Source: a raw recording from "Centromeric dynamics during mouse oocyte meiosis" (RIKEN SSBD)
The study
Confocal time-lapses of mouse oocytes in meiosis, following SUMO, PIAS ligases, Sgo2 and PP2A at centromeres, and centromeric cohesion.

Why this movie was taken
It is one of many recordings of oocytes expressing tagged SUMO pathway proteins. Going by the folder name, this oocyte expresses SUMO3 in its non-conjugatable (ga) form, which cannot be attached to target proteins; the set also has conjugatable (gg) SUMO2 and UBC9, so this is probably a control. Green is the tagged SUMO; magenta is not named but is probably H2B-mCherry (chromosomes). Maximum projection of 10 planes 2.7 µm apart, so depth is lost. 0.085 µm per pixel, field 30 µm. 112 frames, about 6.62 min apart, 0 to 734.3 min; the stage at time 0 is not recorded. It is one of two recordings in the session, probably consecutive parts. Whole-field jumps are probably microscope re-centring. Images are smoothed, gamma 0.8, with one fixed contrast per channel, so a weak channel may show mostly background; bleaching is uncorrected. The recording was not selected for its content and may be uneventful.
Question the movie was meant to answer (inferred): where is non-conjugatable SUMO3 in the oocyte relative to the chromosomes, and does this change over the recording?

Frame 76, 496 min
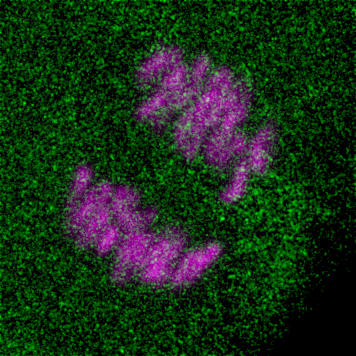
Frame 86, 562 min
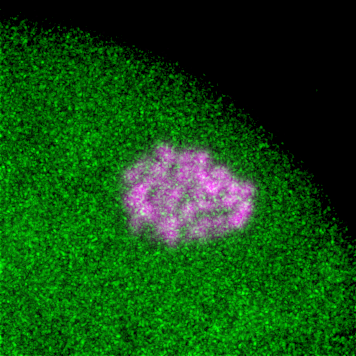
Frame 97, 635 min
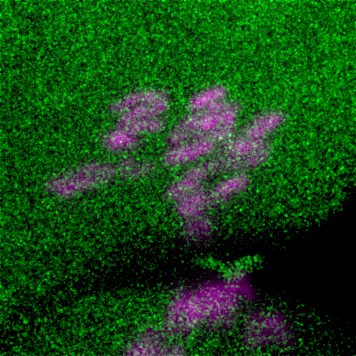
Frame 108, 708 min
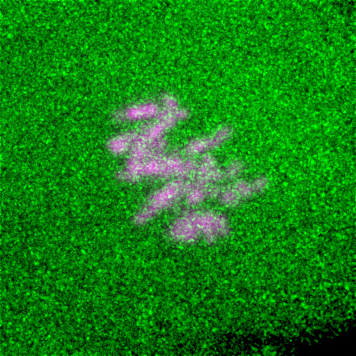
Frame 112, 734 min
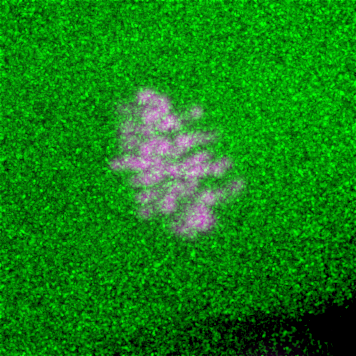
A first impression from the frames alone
Non-conjugatable SUMO3 marks a V-shaped structure at the probable midbody remnant and may persist there for about an hour. Seen: SUMO3ga appears in the cleft as a faint mark at 628 min, a V at 635 min and a sharp crown-like V at 648 min, brighter than nearby cytoplasm. It opens toward the oocyte and its apex meets the polar body chromosomes. A small bright patch also lies just beyond the oocyte edge at 688 min, perhaps the same structure returning to view, which the notes do not mention. Known: mouse oocyte midbodies carry a cap directed at the polar body. Inference: this SUMO cannot be conjugated, so it was probably bound non-covalently (for example by SUMO-interacting motifs) or trapped when the bridge sealed. The crisp shape and contrast are hard to get from freely diffusing protein, but a thick fold of cytoplasm in projection could do it.

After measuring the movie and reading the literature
SUMO seen where the polar body pinches off
In one of three mouse oocytes carrying a SUMO3 mutant meant to be unable to attach to proteins, a small V lit up between egg and first polar body, and in the one oocyte examined with attachable SUMO2 a much brighter bowl or ring lay at the division site; what holds the SUMO there was not tested.

Tests that the mechanism needs (inert fluorescent protein, midbody marker, SIM-dead SUMO3ga, FRAP, single z-planes) cannot be run on these projections. What follows concerns place and brightness, not binding.

In 1 of 3 SUMO3ga oocytes a green V lies between egg and first polar body. Anaphase I begins between frames 75 and 76; the cleft enters view at 95-96, and the V is visible in frames 96-101, clearly in 97-100. It opens toward the egg, its apex meets polar body chromosomes, and it measures about 4.4-5.8 by 2.2 µm. It carries little H2B colour. Its ridge is 1.7-2.0 times median egg cytoplasm in 98-100, but not above the cytoplasm tail in 96-97. Averaged over a loose mask it is 0.93-1.30 times cytoplasm, within what the same mask gives over random cytoplasm in every frame. Projection biases thick cytoplasm upward, so a thin object may be more enriched than it appears; equally, projection can draw a folded sheet as a V. A late edge patch (104-108) is not connected to the V and fades below cytoplasm, so about 33 minutes are shown, not an hour.

The other two SUMO3ga oocytes do not repeat it: L6 shows no V in poor focus, and L5 does not show the cleft clearly. In the one SUMO2gg oocyte examined, L21, a green line between the separating sets becomes a bowl and then a ring of 6-8 µm, peaking about 12 times cytoplasm and last seen about two hours after anaphase, with gaps in detection. This supports SUMO collecting at the division site, but paralogue, expression and timing differ, so it does not test non-covalent retention.

The nearest known paper, PMC10654508, describes a mouse oocyte midbody cap facing the polar body, with MKLP1 persisting between egg and polar body. Its live cap was gone by 2:20 after anaphase onset; our V is seen at 2.2-2.8 h, so a remnant or bridge fits as well as a cap. SUMO at somatic midbodies is already in print (PMC7390632), while a fixed-oocyte study places SUMO-2/3 only on chromosomes at anaphase I (PMC11496499). What may be new is SUMO at this site in living oocytes. The source paper was not found, so it may already show this.

I conclude that the V is real and most likely midbody cap, remnant or bridge (about 60%). That SUMO3ga is specifically held there is plausible but weakly supported (about 25%); ordinary trapped cytoplasm is the main rival. The SUMO2gg bowl is the stronger lead.

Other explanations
1. Ordinary cytoplasm with unbound SUMO3ga in a fold or collar of the bridge (about 30%). For: mask mean 0.93-1.30 times cytoplasm, inside the null of the moved mask in every frame. Against: ridge peaks up to 1.97 times; thin sharp arms; strongly enriched object at the division site in SUMO2gg. No inert control.
2. Residual conjugation of ga, association with endogenous SUMO conjugates, or wrong label (about 15%; a mechanism rival that overlaps with the midbody reading). Untested.
3. Autofluorescent debris in the cleft or tag aggregation (about 10%). For: L6 has isolated bright green spots near the edge (frames 62, 66). Against: V keeps shape and orientation and moves with the polar body over five frames.
4. H2B bleed-through or noise (under 2%): red content and persistence argue against.
Projection: a maximum projection could turn a curved sheet or fold into a V, and cannot show whether the V touches egg or polar body. It also biases thick cytoplasm upward, which would hide rather than create enrichment of a thin object; this is inference. Smoothing, gamma and clipping raise apparent contrast to the cleft.

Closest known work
Nearest, PMC10654508 (opened, passages read): mouse oocyte meiotic midbody cap facing the polar body, with MKLP1/RACGAP; remnant sandwiched between egg and polar body. Same site, similar shape and orientation. Differs: the search for SUMO in it returned no passage. What is left as new: SUMO signal at that site in living mouse oocytes, in 1 of 3 SUMO3ga and 1 of 1 SUMO2gg oocytes.
PMC7390632 (opened, passages read): states that SUMO accumulates at the midbody in cytokinesis, citing earlier work; KIF4A SUMOylation promotes abscission in human somatic cells. Covers the general phenomenon; not oocytes and not a ga mutant.
PMC11496499 (opened): fixed mouse oocytes; SUMO-2/3 only on chromosomes at anaphase I, Aurora-B on the midzone; no telophase stage listed. It is a result against early midzone SUMO, though an earlier stage than the V.
PMC6679583 (opened, passages read): SUMO controls central-spindle proteins in C. elegans oocyte anaphase I.
PMC9194678 (opened, passages read): SUMO in mouse oocyte nuclei and near MII chromosomes; no midbody passage returned.
PMC13689505 (review of midbody remnants; not opened).

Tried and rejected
Came out against or limited the claim: whole-mask brightness is within the cytoplasm null in all four clear frames; frames 96 and 97 peaks are not above the cytoplasm tail; the late patch is above the tail only in 104 and below cytoplasm in 107-108; L6 shows no V in displayed cleft frames, with poor focus; L5 lower-edge patch in frame 112 has no green excess (0.621 v cytoplasm p99.9 0.699; frames 107-110 hover around the p99.9 value), so it is not counted; a fixed-cell study sees SUMO-2/3 only on chromosomes at anaphase I.
Rejected: H2B bleed-through and noise. Crashed and rerun: checks (rerun as 31). Not opened: SUMO2gg part-2 recordings and UBC9; by analogy with a check they probably precede division. Not possible here: z-planes, inert control, midbody marker, FRAP. ROIs were placed by hand on the visible V, which favours finding a peak.

